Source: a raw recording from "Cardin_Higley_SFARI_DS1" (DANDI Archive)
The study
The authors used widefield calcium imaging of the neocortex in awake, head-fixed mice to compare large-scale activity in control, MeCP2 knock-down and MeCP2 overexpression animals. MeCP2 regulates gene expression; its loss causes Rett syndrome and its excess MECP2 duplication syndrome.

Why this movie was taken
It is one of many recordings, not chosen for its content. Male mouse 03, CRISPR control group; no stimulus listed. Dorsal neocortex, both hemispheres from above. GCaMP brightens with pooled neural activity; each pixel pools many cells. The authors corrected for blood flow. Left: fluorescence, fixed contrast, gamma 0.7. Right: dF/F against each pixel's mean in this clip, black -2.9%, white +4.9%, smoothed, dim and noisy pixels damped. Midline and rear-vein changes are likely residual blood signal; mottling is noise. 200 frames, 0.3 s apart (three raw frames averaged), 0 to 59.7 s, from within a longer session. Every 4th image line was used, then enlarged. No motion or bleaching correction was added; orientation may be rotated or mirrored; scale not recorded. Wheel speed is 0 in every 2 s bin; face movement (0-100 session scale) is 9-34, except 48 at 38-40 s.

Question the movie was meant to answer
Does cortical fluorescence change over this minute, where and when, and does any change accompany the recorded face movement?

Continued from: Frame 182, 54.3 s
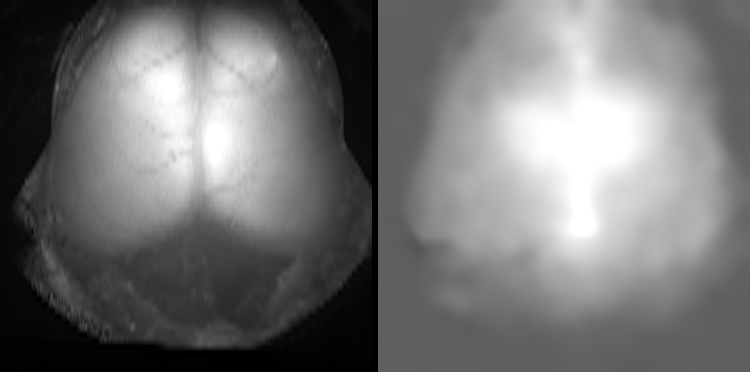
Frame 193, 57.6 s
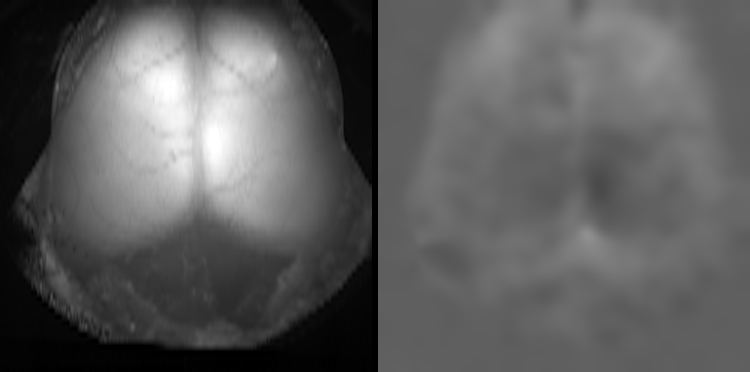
The cortex ends the burst within about a second, then its frontal network becomes the most active part. By 54.9 s the saturated central foci are gone, as expected if synchronous sensorimotor firing stopped and neurons cleared calcium. A broad bilateral elevation of 1-2% persists through 56.4 s, with a small second rise at 55.5 s, probably weaker ongoing firing plus residual blood signal. By 57.0-57.3 s matched anterolateral frontal bands reach about 2%, while medial central cortex is near 1% and posterior cortex lower. By 57.6 s the frontal bands are easing and medial central-to-posterior cortex in one hemisphere dips about half a percent below average, a local lull that noise could exaggerate.

This frontal bias resembles 54.0 s. Here face movement has fallen from 34 to 11, as at 17.1 and 26.4 s, when it was also low. Frontal bands alone therefore tend to occur when the face is fairly still, whereas the strong medial bursts occur in the bins with more face movement.

The rear midline stays near the display ceiling to 55.8 s, spreads along both posterior borders and fades later than the foci, again suggesting delayed venous signal.

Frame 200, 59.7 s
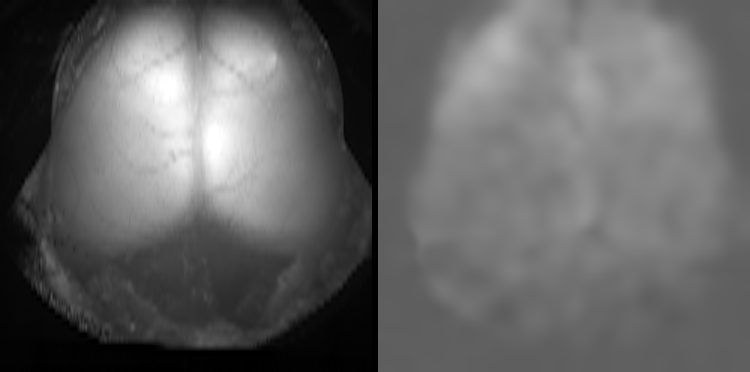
The cortex ends the minute with its frontal network switching on and off while the medial network fires no further burst. The one-sided central dip from 57.6 s has largely filled in by 57.9 s, so it was a brief local lull at most. The anterolateral frontal bands fade by 58.2 s, return on both sides at about 2% by 58.8 s, weaken by 59.4 s, then return at 59.7 s, more strongly on one side. Intermittent firing in anterolateral motor and orofacial areas is probable. A weak midline rise at 58.8-59.1 s never becomes paired medial foci, so frontal activity need not lead to a burst within a second.

Most cortex finishes about 1% above average, having started one to two percent below. Bleaching would drive the opposite trend; higher background drive is likely, but the midline and the tissue behind the cortex drift upward too, so residual blood signal probably contributes.

Face movement is 11 in these last bins. Across the clip, six of the seven large medial bursts (all but the one at 20.4 s) fall in bins scoring 29 or more, against 9-22 for most of the minute. Medial activity thus accompanies face movement repeatedly, whereas frontal bands often appear without it.

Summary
The neocortex of this awake, still control mouse climbed slowly from a low-activity state to a higher one and fired large, brief bursts, mostly when its face moved more. When many neurons spike together, calcium enters and GCaMP brightens within one or two 0.3 s frames; as firing stops and calcium is cleared, it dims. The hemispheres mostly changed together, probably through shared thalamic or neuromodulatory drive and callosal links.

Between bursts the cortex averaged about 1.6% below its clip mean in the first 5 s, 1.2% below at 6-20 s, close to the mean at 30-36 s and 1% above it at the end. Large bilateral bursts strongest in medial central cortex came at 5.4, 20.4, 28.8, 38.1-39.0, 46.8, 49.2 and 54.3 s, the later ones reaching 4-5%. Smaller rises came at 35.1 and 45.0 s. A second pattern, paired anterolateral frontal bands, appeared alone at 17.1, 26.4, 57.3 and 58.8 s, and just before medial bursts at 20.1, 37.5 and 54.0 s. Rear-midline signal, probably largely venous, rose with many bursts and often outlasted them.

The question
Yes, within the limits of 2 s bins. Fluorescence changes over the minute as a slow rise with bilateral bursts on top. The strongest changes are in medial central areas, probably motor and adjoining somatosensory cortex; a separate pattern occupies anterolateral frontal cortex.

The changes do accompany face movement. Six of the seven large bursts fall in the eight bins that score 29 or more (5.4, 28.8, 38.1, 46.8, 49.2, 54.3 s); the other two of those bins hold the 37 s frontal bands and the decay of the 38-39 s event. The burst at 20.4 s (score 19) is the exception. Bin by bin, medial central fluorescence correlates with face movement (r = 0.69; 0.85 with the slow trend removed, and 0.78 of that without the 38-40 s bin), and no shift of the face record along the clip matches as well. A second recording of this mouse and one of another control mouse show the same relation (0.83 and 0.64), though both include running. The bins cannot show order or cause. Movement also drives blood signals in awake mice [PMC8802326], and activity-independent fluorescence can change by about 1% at locomotion onset [PMC12119086], so part of the shared signal may be vascular. Sideways image shifts stayed below 0.05 of a displayed pixel, too small to explain the bursts.

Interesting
1. The two cortical patterns relate differently to the face. Medial bursts follow the score closely, while frontal bands often appear when it is low (9-16), although the bands at 37.5 and 54.0 s fall in bins of 30 and 34. Frontal bands could reflect small mouth movements the score misses, preparation, or a quiet-state rhythm. Confidence is high in the two patterns and low in the cause. Frame-by-frame video split into whisker, nose and jaw, over the whole session, would test it.

2. Frontal activity led three medial bursts by 0.3-0.6 s (20.1, 37.5, 54.0 s), but at least four frontal episodes led to none within a second. Confidence in a real sequence is low. Whole-session lag analysis, then optogenetic silencing of frontal cortex, would test it.

3. The baseline rose by over 2% and post-burst troughs disappeared as face movement became more frequent. Increasing arousal would explain both, although the midline and tissue behind the cortex drift upward too, so slow blood signal could mimic it. Confidence is high in the shift and low in its cause. Pupil tracking, noradrenaline or acetylcholine sensors and a separate blood-volume channel would help.

4. The rear midline jumped with fast bursts yet decayed more slowly than cortex, notably at 39.9, 50.1 and 55.8 s. With image shift largely excluded, imperfect blood correction, scattered cortical light and delayed venous change could combine, with possible retrosplenial firing. Confidence is moderate that sources are mixed. Calcium-independent reference fluorescence and local electrode recordings would separate them.

